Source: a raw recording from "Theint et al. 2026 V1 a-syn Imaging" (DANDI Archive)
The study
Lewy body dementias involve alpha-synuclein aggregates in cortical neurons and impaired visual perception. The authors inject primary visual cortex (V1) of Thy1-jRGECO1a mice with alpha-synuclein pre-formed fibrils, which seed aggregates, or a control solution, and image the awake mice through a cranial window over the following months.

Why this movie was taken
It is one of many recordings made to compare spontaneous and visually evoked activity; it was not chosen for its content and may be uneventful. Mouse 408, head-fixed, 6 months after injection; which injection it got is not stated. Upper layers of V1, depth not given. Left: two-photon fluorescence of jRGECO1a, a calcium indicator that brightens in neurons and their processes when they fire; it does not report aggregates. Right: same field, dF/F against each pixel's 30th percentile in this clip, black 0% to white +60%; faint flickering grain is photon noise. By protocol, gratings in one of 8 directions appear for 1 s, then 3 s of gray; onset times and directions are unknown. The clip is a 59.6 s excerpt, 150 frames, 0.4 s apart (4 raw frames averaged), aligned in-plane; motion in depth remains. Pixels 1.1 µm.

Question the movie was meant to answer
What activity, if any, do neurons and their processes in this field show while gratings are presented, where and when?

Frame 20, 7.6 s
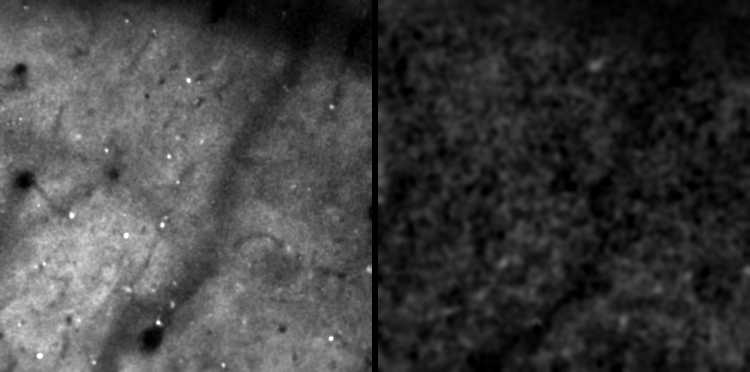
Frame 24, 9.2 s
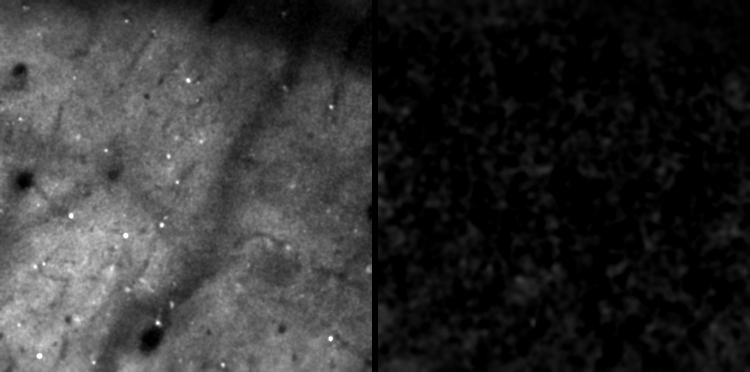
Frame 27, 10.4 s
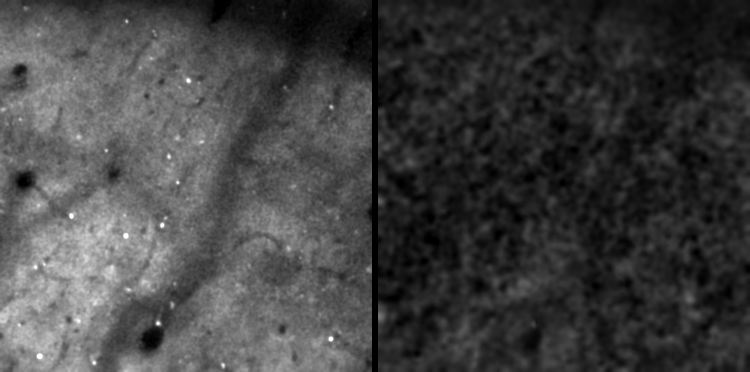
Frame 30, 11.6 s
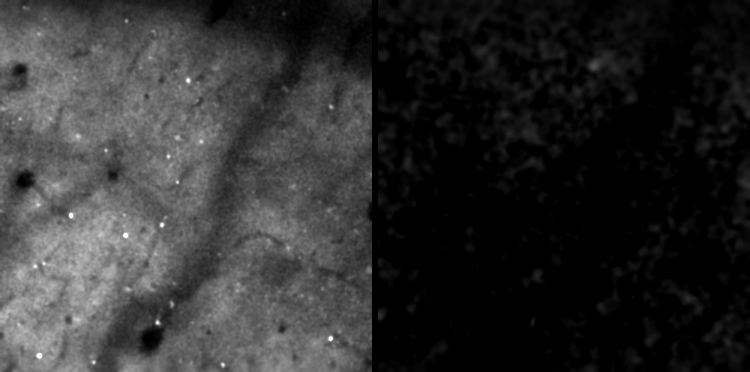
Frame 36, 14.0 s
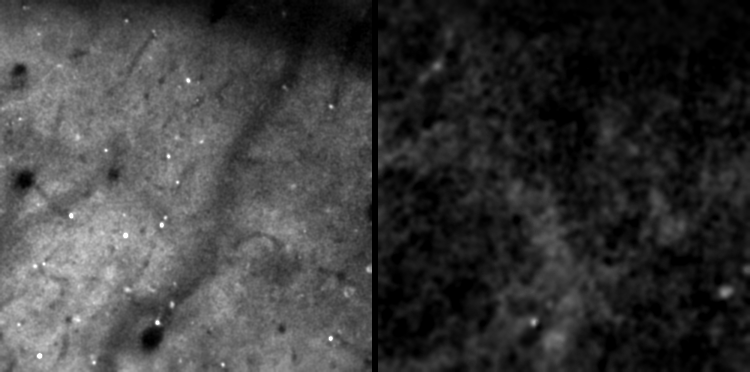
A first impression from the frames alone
Two recurring small sources share the 4 s stimulus period at different phases, the upper one leading by about 0.4-0.8 s. Seen: in the notes' times, the upper source peaks at 2.8-3.6 s of each 4 s block (7.6, 11.6, 19.2, 31.2, 42.8, 47.6, 59.6 s). The lower one is mostly active from 3.6 s of one block to 0.8 s of the next (8.0, 16.0-16.8, 19.6, 24.4, 28.4, 32.0, 48.4, 52.4 s). In cycles where both are active (7.6/8.0, 19.2/19.6, 31.2/32.0 s) the upper one starts first. Inference: with a 1 s grating this offset could separate an onset-driven process from an offset-driven or delayed one. The main rival is vascular: the upper source peaks as the vessel shadow is widest and both lie near vessels, so a mechanical or optical wave could order them.

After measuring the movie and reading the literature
Two spots follow the gratings, one slightly later
In one awake mouse's visual cortex, two small calcium sources brighten in step with the 4-second cycle of striped images, one about half a second before the other in the 4 of 15 cycles where both were active; many sources in all five grating movies examined lock to that cycle at assorted times, so this is probably ordinary variety in visual responses.

What cannot be tested comes first: stimulus onset and direction are missing and my attempt to recover onset failed (p=0.17), so the onset-versus-offset idea stays open. No other movie matched this field, so the pair itself cannot be repeated.

What is seen: two compact sources in upper V1 follow the 4 s grating cycle. The best period is 4.0 s for both and 0 of 5000 surrogates reached the locking. Each is active in 8 of 15 cycles and both in 4; in 4 of 4 the upper source rises first, by 0.37-0.85 s. The lag survives dropping any cycle and splitting the clip. It is one or two frames, and the pair was chosen by eye. The lower source's locking is not significant on the four left-panel events alone (p=0.09).

The wider pattern is plainly visual. In five of five grating movies 12-21 of the 60 strongest sources lock at p<=0.01, and 0 of 60 in the one spontaneous movie. Phases vary; 43 of 66 pairs of locked sources in this clip differ by at least 0.4 s. The reported pair is therefore unremarkable.

Evidence against my reading: the upper vessel shadow's width is locked to the cycle, and full nuisance regression removes the upper source's significance (p=0.17; reduced version p=0.09). Local displacement near it is weakly locked (p=0.04), and 9 of 60 random spots lock at p<0.05. However, real vessel and motion traces explain no more than the same traces with cycles permuted (p=0.33-0.75), the fold survives vessel or motion terms alone, and the residual cross-correlation still peaks at +0.4 s. Flank spots change under 3% against 22.7%. Depth motion is untested.

Processing: averaging four frames cannot readily make the lag; with zero true lag a simulation never gave the observed mean (assumed noise). dF/F scaling did not create the sources, which are in the fluorescence panel. The excerpt limits cycles to 15 and hides onset.

Mechanism is inferred. Shared onset with different duration gives only up to 0.3 s of half-rise lag, so some true delay is likely; its cause is untested. Indicator half-decay of 110-180 ms is too short.

Nearest opened paper: PMC10849505, with diverse peak times and activity after gray onset in superficial V1. What is left is one more example. The source paper was unreadable. The injection is unknown, so nothing here bears on alpha-synuclein.

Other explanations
(1) Vessel width or shadowing, about 4%. FOR: upper shadow width is itself 4 s-locked (fold R2 0.25, p<0.0005), and the 23-term regression including it left the upper fold non-significant (p=0.17; lower 0.002); a reduced motion+vessel regression left p=0.09 upper and 0.0135 lower. AGAINST: vessel terms alone leave both folds significant (p=0.0025, 0.0045); real vessel traces explain no more than the same traces with cycles permuted (upper R2 0.080 v median 0.111, p=0.75; lower 0.097 v 0.097, p=0.50). Per-cycle width does not predict upper events (r=-0.01), and 12 flank spots change -2.8 to +2.9% against 22.7% at the source. (2) In-plane motion, about 3%: displacement sd 0.12-0.20 px; correlation with the lower reaches -0.35 and local vertical displacement near the upper is weakly locked (p=0.04). Motion alone leaves folds significant (p=0.01, 0.0025) and explains no more than cycle-permuted motion (p=0.44, 0.33). Depth motion is not measurable. Control sites: 3 of 24 puncta and 9 of 60 random spots locked at p<0.05, above chance for the spots, perhaps from locked neuropil. (3) Whole-field brightness: not locked here (p=0.20); rejected. (4) Chance or selection of this pair's exact lag, about 5%: locking is not chance. (5) Indicator kinetics alone, about 3%: published somatic half-decay 110-180 ms is too short.

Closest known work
Nearest opened: PMC10849505 (passages): two-photon imaging in superficial mouse V1, diverse peak times and a subpopulation active about 300 ms after gray onset. Same: early and late activity around gratings. Differs: 250 ms static sequence gratings and L2/3 cells. PMC4537103 (passages): grating flashes evoke early activity and a delayed reactivation lasting about 2 s in mouse V1; flashes, L2/3. PMC6181368 (passages): Thy1-jRGECO1a, V1, gratings in 8 directions; somata at 100-250 µm, half-decay 110-180 ms; no early/late pairs in the passages. PMC5519560 (passages): V1 neuropil responses to gratings; no offset timing found. PMC6971207 (passages): phase-reversing gratings, layer 4. PMC11039481 (passages): illusory gratings give later V1 responses. PMC9072422: search entry only, ON/OFF domains. Left as new: only that two particular sources in this field show such timing.

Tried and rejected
Recovering onset from raw start frames: R=0.33, p=0.17, not significant. Vessel width as cause: regression was ambiguous, resolved against it by cycle-permuted controls. Unequal response duration: covers about half of the half-rise lag. Matching the field to other mouse-408 movies: no match. A 12 s recurrence of strong upper events (7.6, 19.2, 31.2, 42.8 s) has no event near 55 s. Averaging artefact: in simulation, 0.4 s bins with zero true lag and assumed noise gave a half-rise lag sd of 0.08 s and never a mean of 0.56 s in 3000 runs.

